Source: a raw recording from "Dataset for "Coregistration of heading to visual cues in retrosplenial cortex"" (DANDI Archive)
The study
The authors image calcium activity in posterior dysgranular retrosplenial cortex of awake, head-fixed mice inside a round, air-floated chamber with visual cues on its wall, to study how the sense of heading is related to visual landmarks.

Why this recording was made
It is one of many in the collection, not chosen for what it shows, and may be uneventful. Two sets of wall cues were swapped between recordings; this one uses the second. A motor turns wall and floor around male mouse SKKS088. Excitatory neurons express GCaMP6s (Slc17a7-Cre transgenic), which brightens as calcium rises with firing. One two-photon fluorescence panel, 1.09 µm per pixel, about 520 µm across. The 150 frames cover 0 to 59.6 s, 0.4 s apart, each averaging 4 raw frames (timed at 10 frames/s as in the paper; the file states about 20). The excerpt is from the first rotation block, lit according to the protocol. Heading starts at 321 degrees; full turns end at 17.7, 35.4 and 53.1 s. Cue positions are not recorded. Sideways motion was corrected, but focus shifts remain; the image is cropped, lightly smoothed, shown at fixed contrast, and may be rotated or mirrored.

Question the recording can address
Does the fluorescence of individual cells change during the rotation, and does any change bear a relation to heading across turns?

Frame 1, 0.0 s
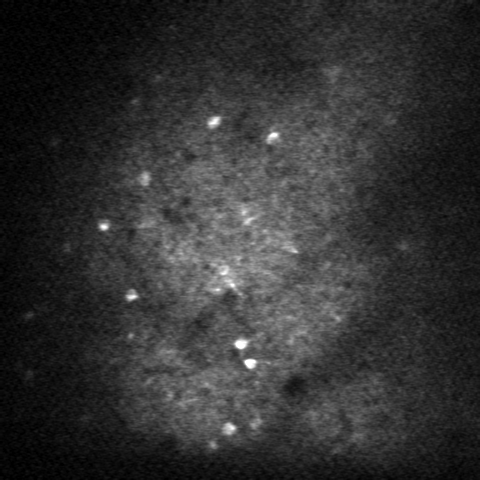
Excitatory neurons of the dysgranular retrosplenial cortex lie here within a felt of dendrites and axons, the neuropil. From other work, this area combines visual input with head-direction signals from the anterior thalamus and postsubiculum, and some of its cells fire at preferred headings tied to landmarks. With the mouse's head fixed, turning the chamber shifts the wall cues without the matching vestibular signal, so a cell that brightens at the same heading on each turn would be following visual landmarks or something locked to them, such as floor motion or the mouse's own movement. Spikes open voltage-gated calcium channels, and GCaMP6s reports the calcium within a few hundred milliseconds but fades over a second or more, so a response will trail the heading that caused it.

At the start, heading 321 degrees, about eight cell bodies roughly 10–15 µm wide stand out from diffuse neuropil fluorescence. Two neighbours are brightest, one with a thin process, probably a neurite. A fainter ring near the centre fits a soma whose nucleus excludes the indicator; the dark round gap below is probably a vessel. Most neurons are presumably too dim to separate. One frame cannot tell firing from high resting fluorescence: strong expression or indicator-filled nuclei would also look bright.

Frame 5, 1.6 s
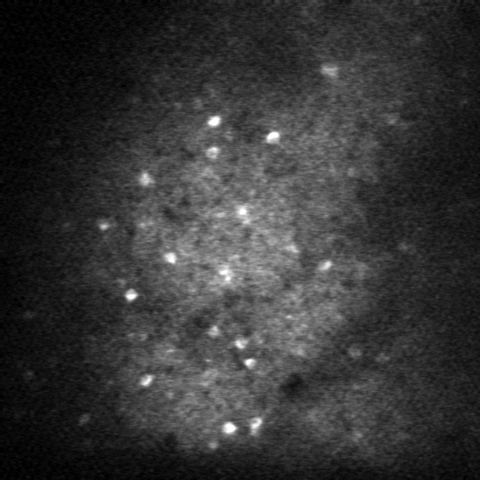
Different excitatory neurons are becoming active one after another while others fall quiet, probably as separate bouts of firing raise somatic calcium and earlier ones clear. A soma below and to the left of the bright pair and another to the right of centre appear by 0.4 s; one beside the pair follows at 0.8 s, one left of centre brightens from 1.2 s, and another is clear only at 1.6 s. Meanwhile the pair dims gradually, as expected when pumps and buffers lower calcium after a burst, so its early brightness was not just high expression.

A focus shift probably contributes early, since fine neurites disappear and a central process gives way to a round soma by 0.4 s. It less easily explains the later, staggered onsets alongside steady cells. The chamber has turned only about 33 degrees, so this succession could reflect heading, motion onset or arousal; later turns must separate them.

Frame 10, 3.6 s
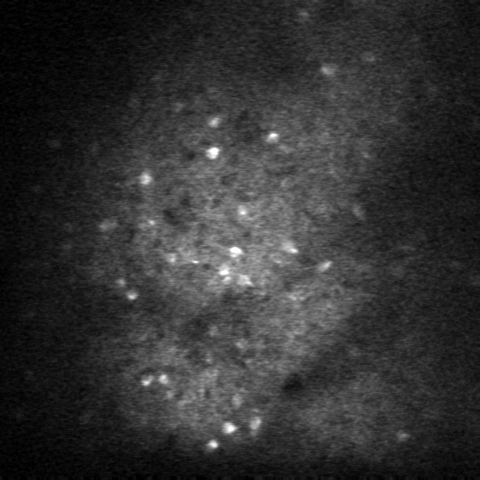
Activity keeps passing between individual excitatory neurons as the chamber turns to about 73 degrees from its start. A soma near the centre, indistinct at 2.0 s, appears at 2.4 s, peaks around 2.8 s and then holds or dims slightly, probably a short firing bout. In the upper part of the field, the ring-shaped soma with an indicator-poor nucleus, already on since 1.6 s, brightens again at 3.2 s while its neighbour about 32 µm away fades, so its bout began near 33 degrees. At the lower edge, the outer of two somata doubles its signal at 2.4 s (49 degrees). Two cells below the centre fade almost into the neuropil, as does one to its left.

Several changes cluster between 2.0 and 2.4 s, so a small focus shift or a shared rise in drive may contribute there. Neither easily explains the later second rise of the ring-shaped cell beside a fading neighbour. Staggered activity of intermingled cells would fit different preferred headings, but a first pass cannot separate these from spontaneous or movement-related firing; the central, ring-shaped and lower-edge cells are useful ones to check on the next turn.

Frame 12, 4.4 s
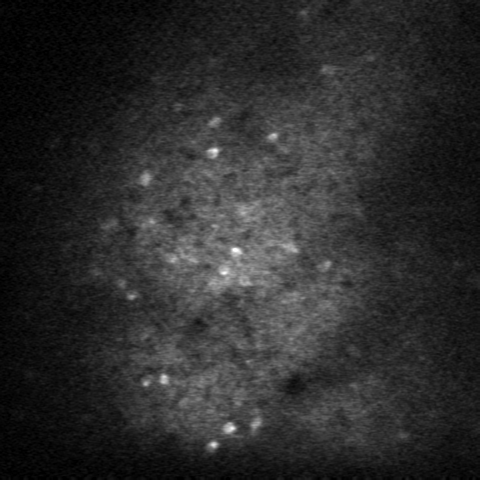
Many of the active neurons dim together over this interval, as the chamber reaches about 90 degrees from its start, most simply because firing has slackened and calcium is being cleared. The upper ring-shaped soma falls from its recent peak, its neighbours dim too, and the soma above the brightest central cell sinks toward the neuropil by 4.4 s. Each cell slides down smoothly from its own starting time rather than dropping in one step, which is how GCaMP6s behaves once spiking slows.

A focus shift could also dim many cells together, but the dark, unlabelled cell bodies in the surrounding neuropil keep their pattern, so it is not needed as the main cause. The loss is uneven: two somata at the lower edge stay fairly bright, and in the close pair to their left the right-hand cell, which came up at 3.6 s, peaks at 4.0 s as its partner declines. The shared dimming may reflect falling arousal or drive as well as heading, so it is weak evidence for tuning.

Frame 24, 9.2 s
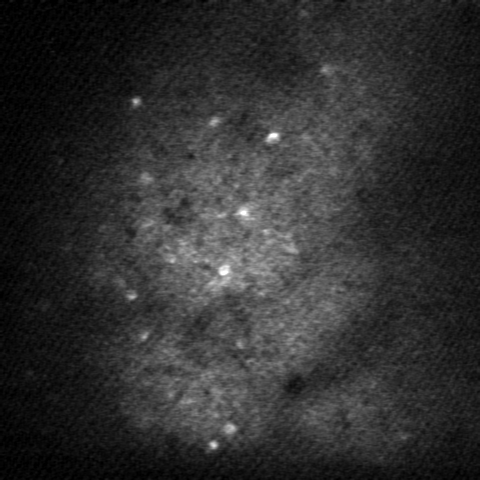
The set of active excitatory neurons turns over almost completely as the chamber goes from about 90 to 187 degrees from its start. The lower-left pair, the upper ring-shaped soma and the brighter of two central somata fade over 4.4-6.4 s, as expected if firing stops and calcium clears over a second or two. Others then come on separately: a soma at the upper left edge of the active group appears by 6.0 s, is bright from 6.8 to 8.4 s and then weakens, while an upper soma to its right, bright at the start and nearly dark by 6.8 s, climbs again from 8.0 s and is bright by 8.8 s.

A soma just above the centre lights up by 9.2 s with the lower central one, which was also active up to 4.4 s. Like the upper soma's, this is a second episode within one turn, which fits a single narrow preferred heading poorly, although a thin process crossing the lower central soma's place at 6.8 s suggests that focus may have moved there. Steadier neighbours make focus alone an unlikely cause elsewhere. The two upper cells are good tests for turn two.

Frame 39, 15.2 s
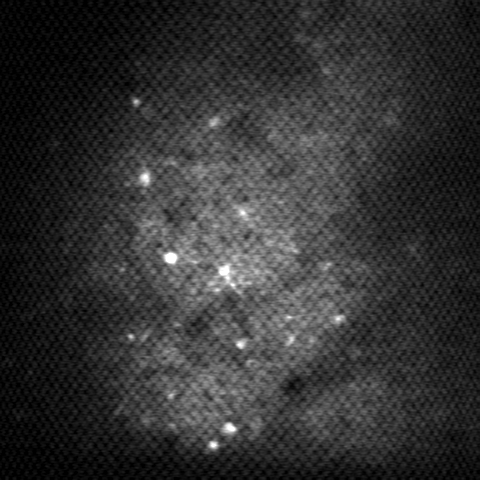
Activity continues to pass between intermingled excitatory neurons as the chamber turns from about 187 to 309 degrees from its start. The upper soma bright since 8.8 s dims from 11.2 s and has sunk into the neuropil by 15.2 s, as expected when firing stops and calcium is cleared. Its left neighbour jumps up at 12.0 s, peaks near 13.2 s and fades, a sequence that opposes a common brightness change.

The left-of-centre neuron, which fired briefly at 1.2-3 s, climbs unevenly from about 10 s and stays very bright from 12.4 s. This rise is slower than GCaMP6s alone requires, so firing probably built up and calcium accumulated, across a broad range of headings. Below the centre, the upper member of the pair that was bright at 0.0 s comes back on at 11.6-12.0 s, in step with the upper left neighbour, which was also bright at the start; shared input could drive them.

The lower central soma dims by 12.4 s and recovers by 15.2 s, but neurites appearing beside it suggest a focus shift. With one turn still incomplete, this sequence cannot yet establish heading tuning; the left-of-centre cell, already active at two headings, is the clearest one to retest.

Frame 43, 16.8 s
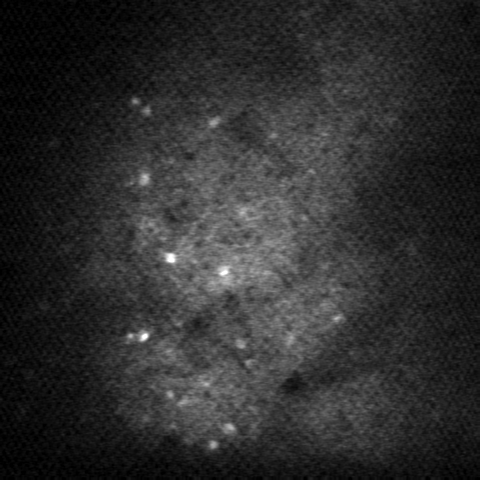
One excitatory neuron starts a new bout of activity as several others wind down, with the chamber turning from about 309 to 342 degrees from its start. The right-hand cell of a close pair on the lower left is only a faint streak until 15.6 s, lights up by 16.0 s (325 degrees) and stays bright to 16.8 s, while its partner changes little. Meanwhile the two lower-edge somata, the one below the centre and an upper-left one dim gradually, as expected if firing has slowed and calcium is being cleared. The left-of-centre cell stays bright and weakens only at the end.

The central soma loses its neurites between 15.6 and 16.0 s, so a small focus shift may contribute to its dimming and to the new cell's rounder appearance. That cell's persistence while neighbours fade still favours firing. This pair lies about 50 µm from the one active near 90 degrees, so it consists of other neurons, and their separate times are compatible with different preferred headings, though only another pass can test that.

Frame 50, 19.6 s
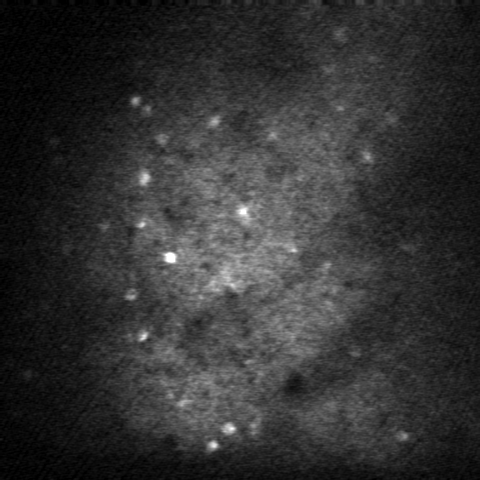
Individual excitatory neurons switch their firing on and off as the chamber completes its first turn and reaches about 39 degrees into the second, probably alongside a small change of focal plane. The left-of-centre neuron dims from 16.8 to 18.8 s, then partly recovers at 19.2 s and is very bright at 19.6 s. That jump fits a new firing burst, with calcium entering faster than it is cleared. A soma above the centre rises from 18.8 s, while a left-hand one, clear by 18.4 s, weakens and the lower-left pair dims.

The lower central soma gives way to neurites by 19.2 s, and faint somata appear across the upper right, both suggesting that deeper or shallower tissue has come into view. The left-of-centre cell's late jump is harder to attribute to focus alone. The same cell also brightened near 33-49 degrees at the start of turn one, so its jump at 39 degrees is a first match across turns. Its long bout near the end of turn one, and its dark spell through the middle of that turn, show that it does not have one narrow preferred heading.

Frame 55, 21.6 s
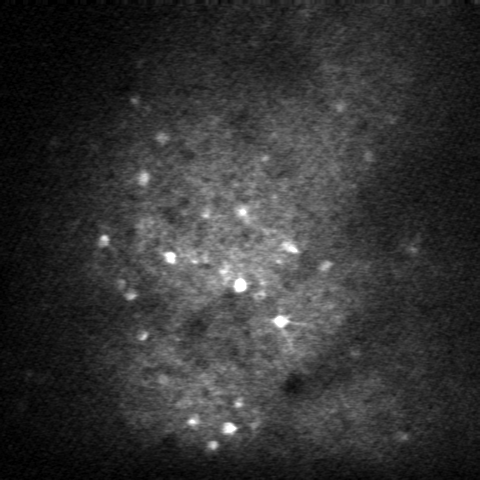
Several excitatory neurons start firing bouts one after another as the chamber turns from about 39 to 79 degrees into turn two. A central soma, lying just below and to the right of the lower central one of turn one, emerges among neurites at 20.4 s, is very bright by 20.8 s and stays so. It sits about 40 µm from the soma that rose at 2.4-2.8 s, so it is another neuron, and it showed no bout anywhere in turn one, including near these 55-63 degrees.

To its lower right, another soma first lights at 21.2 s and flares by 21.6 s with two branching processes, probably dendrites whose calcium rose with the burst. A far-left cell also brightens from 21.2 s, while the left cell that peaked at 20.0 s fades. The outer lower-edge soma peaks at 20.0 s (47 degrees), close to its rise at 49 degrees in turn one, a possible repeat, although it also fired elsewhere in that turn. Focus may help reveal some cells, but neighbours and neuropil stay steady enough to favour firing for the strongest rises. The ring-shaped upper cell that fired at 1.6-5 s stays dark, which weakens heading as its explanation.

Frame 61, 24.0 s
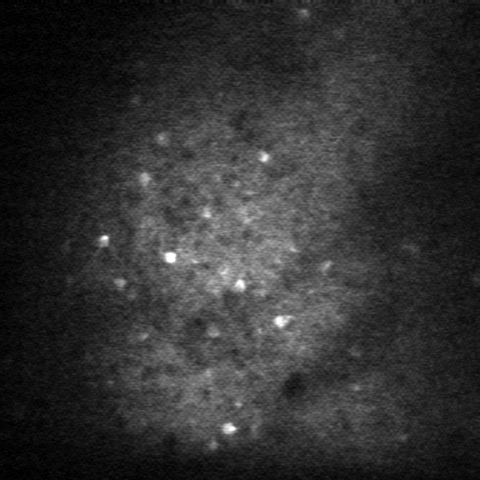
Some excitatory neurons end their bouts while others start, as the chamber turns from about 79 to 128 degrees into turn two. The central soma that came on at 20.8 s dims steadily from 22.4 s, as expected when firing slows and calcium is cleared. Because this neuron was silent in turn one, its fade has no first-turn counterpart. Two somata above and right of it also fade.

An upper soma rises at 22.0 s and stays bright from 22.4 s, opposing a common brightness change. It lies about 55 µm from the ring-shaped cell of turn one and was dark through that turn, so it is a newly recruited neuron rather than a shifted repeat. Left of the midline, a small soma brightens with a process above it, probably a dendrite, peaks near 22.8 s and weakens by 24.0 s.

The lower-right cell stays bright but loses its branches, through calcium clearance or slight defocus. The left-of-centre cell has now stayed bright for about 90 degrees, whereas at 79-128 degrees in turn one it was fading, evidence against narrow, stable tuning.

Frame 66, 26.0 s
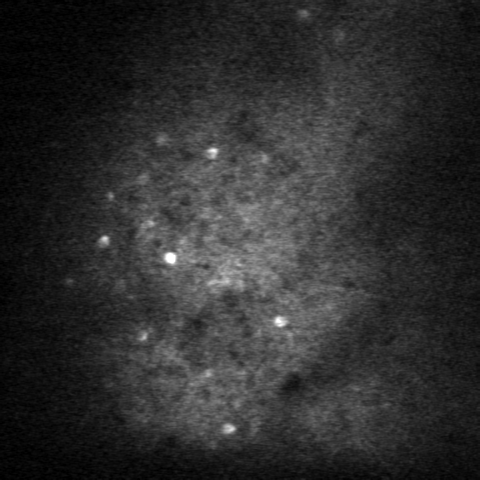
Activity passes from one upper excitatory neuron to another as the chamber turns from about 128 to 169 degrees into turn two. The upper soma bright since 22.4 s dims steadily, as expected when firing stops and calcium is cleared. About 55 µm to its left, a soma indistinct at 24.4 s appears by 25.2 s and is bright by 25.6 s, probably a fresh burst, since a shared focus or brightness change would not readily produce these opposite courses. It lies where the ring-shaped cell fired at 1.6-5 s, so the same neuron has now started near 33 degrees in one turn and near 150 in the next, which opposes stable heading tuning.

The two upper cells that were bright around 140-185 degrees in turn one stay dim here: neither the upper-edge soma nor its partner to the right repeats. The central soma merges into neuropil by 25.6 s, near 160 degrees. Two left-hand cells emerge faintly at 26.0 s.

The left-of-centre neuron stays bright across about 130 degrees, probably through sustained firing, though display saturation could hide modulation.

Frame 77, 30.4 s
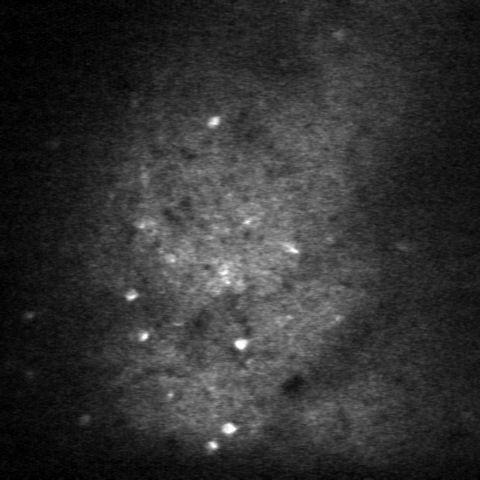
The left-of-centre excitatory neuron ends its long bout as others fire up, with the chamber turning from about 169 to 258 degrees into turn two. It dims from 26.8 s and is only faint by 30.4 s, a slow, uneven fall that fits declining firing and calcium clearance. In turn one it rose from about 211 degrees and was very bright by 252, so falling over nearly the same headings argues against stable heading tuning.

A soma below the centre and another at the top are faint at 27.6 s and bright by 28.0 s, near 210 degrees. The same two neurons, over 240 µm apart, came on together at 12.0 s (244 degrees) in turn one and were both bright at 0.0 s. They look like partners sharing an input or a network state, and their onset is about 35 degrees earlier this time, so any heading match is loose. A focus shift may help, but both persist, favouring firing.

The right-hand cell of the lower-left pair brightens from 26.0 s (169 degrees), having started near 325 degrees in turn one, another mismatch. A left-hand soma follows at 29.6 s and strengthens, so onsets remain staggered.

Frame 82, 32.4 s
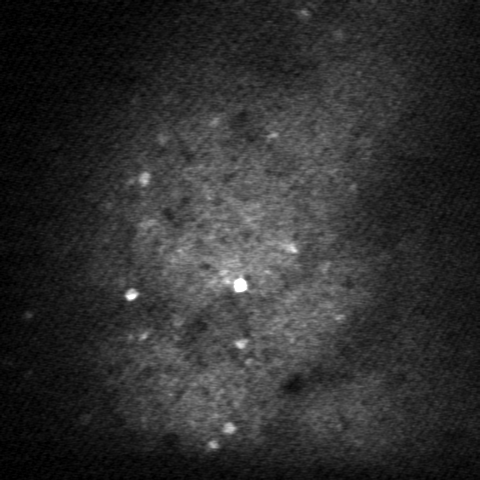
One excitatory neuron just below the centre starts an intense firing bout while several neighbours quieten, as the chamber turns from about 258 to 299 degrees into turn two. Its soma is weak at 30.4 s, very bright by 30.8 s (266 degrees) and still so at 32.4 s. Fine processes join it, probably dendrites. The neurites beside it stay in view, which favours calcium entry over a focus shift. It occupies the same place as the central cell that came on near 55-63 degrees this turn, and it was silent throughout turn one, so firing at both headings now argues against one narrow preference.

An upper-left soma rises from 30.8 s, peaks near 31.6 s and fades, a briefer bout. The top soma, the lower-edge pair and one lower-left cell dim gradually, as expected from calcium clearance, while the other lower-left cell brightens.

The soma below the centre weakens from about 266 degrees, and in turn one it began to fade near 285. With an onset about 35 degrees earlier this time, the two passes overlap in heading without coinciding, a loose match at best.

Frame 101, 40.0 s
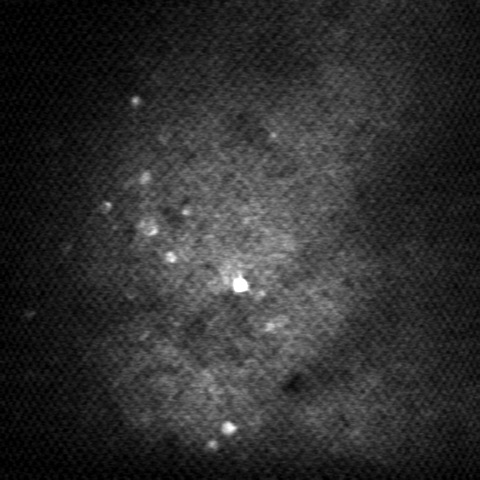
The soma just below the centre probably sustains its firing for about 190 degrees, from before the second turn ends to about 94 degrees into the third, while activity around it passes between cells. In turn two it dimmed past 96 degrees, so this long bout again argues against a narrow preference, although display saturation may hide modulation.

A ring-shaped soma on the left flickers at 33.6-34.4 s, jumps up at 35.2 s, holds to about 38 s and then fades to show its ring again, a sequence that fits a strong burst followed by calcium clearance. To its lower right, the left-of-centre neuron fires a brief bout near 34.0-34.4 s and a longer one at 36.8-39.6 s, so it and the central cell can be active together. The lower of the two somata bright at 0.0 s comes up modestly near the turn's end, close to the heading of its first bout.

A faint ring to the lower right of the bright central cell appears by 38.8 s, but it lies about 12 µm from the branching cell of turn two and is probably a neighbour, so it is not a repeat. The lower-edge pair fades and then returns cell by cell: the outer one by 38.4 s (61 degrees), within about 15 degrees of its rises in turns one and two, the brighter inner one by 39.6 s.

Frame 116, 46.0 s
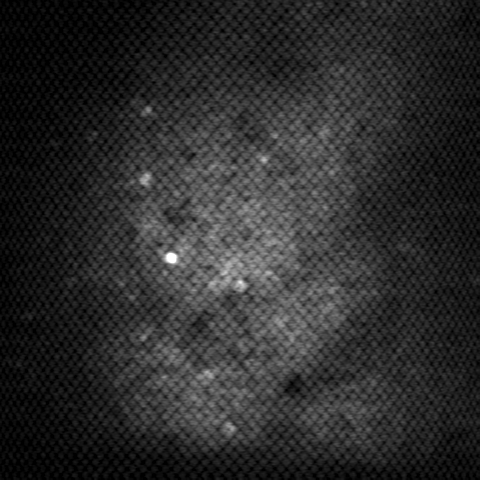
The left-of-centre excitatory neuron begins another strong bout as the bright central one winds down, with the chamber turning from about 94 to 216 degrees into turn three. The left-of-centre soma is dim at 41.2 s, recovers by 42.0 s and is very bright from 42.4 s (142 degrees) to the end. The central soma shrinks and dims from about 43 s, leaving a weak spot by 46.0 s, which fits slowing firing and calcium clearance. These opposite courses about 80 µm apart argue against a shared focus change.

The left-of-centre cell was falling beyond 185 degrees last turn but stays bright here, further weakening stable tuning. The central soma's decline also comes roughly 65 degrees later than in turn two.

Others fire briefly. The branching lower-right cell of turn two lights again at 40.4 s (102 degrees), about 30 degrees later than its onset then and only about half as strongly, and it was silent in turn one. A soma below left of centre is clear only around 40.8 s, and a partial ring above centre shows from 42.0 to 44.0 s. The lower-edge pair fades gradually. Stronger patterned noise late on may hide faint cells.

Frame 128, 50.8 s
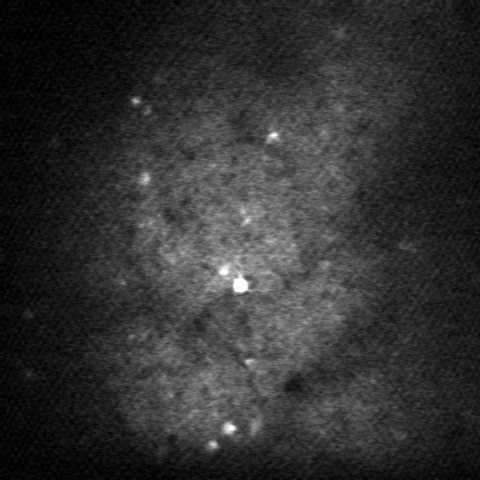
The central excitatory neuron starts a new intense bout as the left-of-centre one quietens, with the chamber turning from about 216 to 313 degrees into turn three. The central soma, a weak spot through 47.6 s, jumps at 48.0 s (256 degrees), is very bright by 48.4 s and stays so, with fine processes, probably dendrites, by 50.8 s. Turn two's jump in the same cell came by 266 degrees, so the two onsets agree within about 10 degrees. Its long bout at other headings and its silence in turn one still argue against one narrow preference.

The left-of-centre soma dims from 46.8 s and merges into neuropil by about 50 s, fitting calcium clearance. The upper-left edge soma is clear by 48.4 s. It is not the upper-left cell that fired near 266-280 degrees in turn two, about 85 µm away, and was dim then, so it adds no repeat.

An upper soma and one beside the central cell brighten together by 50.8 s as the lower-edge pair strengthens. This could be shared activity, though a focus shift may contribute. The upper soma was last strongly active at 163-205 degrees of turn one, and the inner lower-edge cell was dimming near 299 degrees last turn, so neither shows a heading match.

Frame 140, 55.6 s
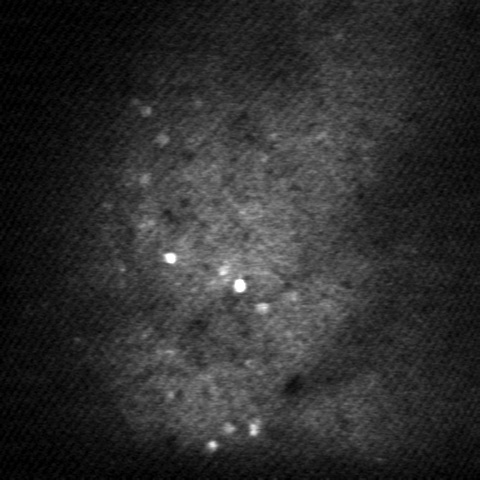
The left-of-centre excitatory neuron starts another intense bout beside the still-active central one, as the chamber turns from about 313 degrees in turn three to 51 degrees in turn four. Its soma emerges by 51.2 s (321 degrees), is very bright by 52.0 s and stays so, probably through sustained firing. At the end of turn one it dimmed across 342 to 22 degrees, so the opposite behaviour here again argues against stable heading tuning.

The cell beside the central one peaks near 53.2 s and fades, a shorter bout. A ring-shaped cell to the lower right comes on by 52.4 s (346 degrees). It lies about 22 µm from the branching cell of turn two and has been silent until now, so it is a newly active neuron without an earlier match. The upper soma dims into neuropil by 55.6 s.

Along the lower edge, the inner cell of the pair dims while the outer one jumps up at 55.2 s (43 degrees) and a third brightens. The outer cell has now risen between about 40 and 61 degrees on all four passes, the recording's most consistent heading match, though it also fires at other headings; its partner's opposite course argues against focus. Several onsets near 52 s allow some shared arousal or focus shift, but the central soma barely changes and the cells then diverge, favouring separate firing.

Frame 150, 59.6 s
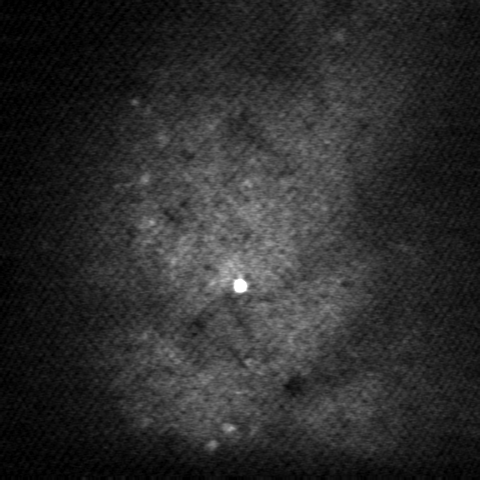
Most of the active excitatory neurons wind down while the central one stays very bright, with the chamber turning from about 51 to 132 degrees into turn four. The left-of-centre soma dims from 56.8 s (75 degrees) and is nearly lost by 58.4 s, as expected when firing stops and calcium is cleared. It stayed bright across these headings in turn two, so its fall again opposes stable tuning.

The lower-right cell and the one beside the central soma also fade by 57.6 s. A lower-left soma flares briefly at 56.8 s, probably a short burst. The dark pattern of unlabelled cells and vessels stays much the same and the central soma does not dim, so falling activity explains the shared decline better than a focus shift.

The outer lower-edge cell peaks at 56.4 s (67 degrees) and fades, as it did near these headings on the earlier passes, so it remains the best candidate for a heading-linked response. The central neuron has begun near 255-265 degrees and stayed bright past the turn's end twice running. Two repeats, silence in turn one and display saturation leave slow, heading-independent bouts equally plausible.

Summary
Excitatory neurons of retrosplenial cortex combine visual and head-direction input. Firing admits calcium, brightening GCaMP6s, which fades over a second or more as calcium is cleared. Throughout, activity passed between intermingled cells while the neuropil changed little. About eight somata stood out at 0.0 s; by 9.2 s the set had largely changed.

The left-of-centre neuron fired in repeated bouts (about 1-3 s, 10-18 s, 19-29 s, off and on from 34 to 40 s, 42-48 s and 51-58 s). The central neuron was silent through turn one, then active at 20.8-25 s, 30.8-46 s and from 48.0 s to the end, when few others remained bright. Two cells, one at the top and one below the centre, were bright together at the start and came on together at 12.0 and 28.0 s. The lower-edge pair varied partly separately. Shared dimming, as at 4-6 s, mostly fits calcium clearance, because the dark background pattern held steady; small focus shifts may add to some changes.

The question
The movie answers partly. Individual fluorescence clearly changes: neighbours follow opposite courses, as at 43-46 s, which focus alone does not explain.

A stable relation to heading is not shown. Among the 60 most active cells, only four or five repeated their course across the three full turns better than chance at the 5% level, where about three would by luck. The 24.0 and 59.6 s frames fall at nearly the same chamber angle (128 and 132 degrees from the start), yet the left-of-centre neuron is bright only in the first and the central one is far brighter in the second. The ring-shaped upper cell began near 33 degrees in turn one and 150 in turn two.

The best candidate is the outer lower-edge cell, which rose at about 40-61 degrees on all four passes. It also fired elsewhere, mostly at 260-305 degrees, and was picked out among many cells, so it is suggestive only. The left-of-centre cell brightened near 35-40 degrees in turns one to three, but also at many other headings. The central neuron's jumps at 30.8 and 48.0 s agree within about 10 degrees, but its 20.8 s bout does not, and turn one has none. With about 3.4 turns and saturation, weak or broad tuning cannot be excluded.

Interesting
1. The central neuron went from silence in turn one to a bout of about 4 s, then one of about 14 s, then one of at least 11.6 s cut off by the end. This could reflect growing recurrent drive, response to repeated cues, or a slow change in excitability. Epileptiform events reported in some GCaMP6 mice are brief and spread over more than 1 mm of cortex [PMC5604087], unlike this single-cell activity. I am confident that the later bouts are longer than the first, but not of a continuing trend or its cause. More turns, stationary and dark controls, and targeted electrical recording would help.

2. The left-of-centre and central neurons changed in opposite directions at 43-50 s, yet were active together around 37-40 s and 52-56 s, and overall their traces are unrelated. Simple mutual inhibition is therefore unlikely, whereas the top and below-centre cells rose and fell together, as if sharing input. Confidence is moderate. Correlating unsaturated traces with pupil, running and whisking, then stimulating one cell while imaging the other, would test this.

3. The number of active cells waxed and waned: of the 60, 34 stood clearly above their surroundings at 2.4 s, 18 at 28.8 s, 11 at 49.2 s, 29 at 52.8 s and 10 at 58.8 s. The rebound near 53 s argues against steady adaptation to the motion. Fluctuating arousal or movement is a plausible cause, since in other work cholinergic and noradrenergic axons across dorsal cortex track pupil size and movement [PMC10238096]. Confidence is low without behavioural data, and a small focus shift may contribute. Pupil tracking, with volumetric imaging and a calcium-independent marker, would distinguish these.

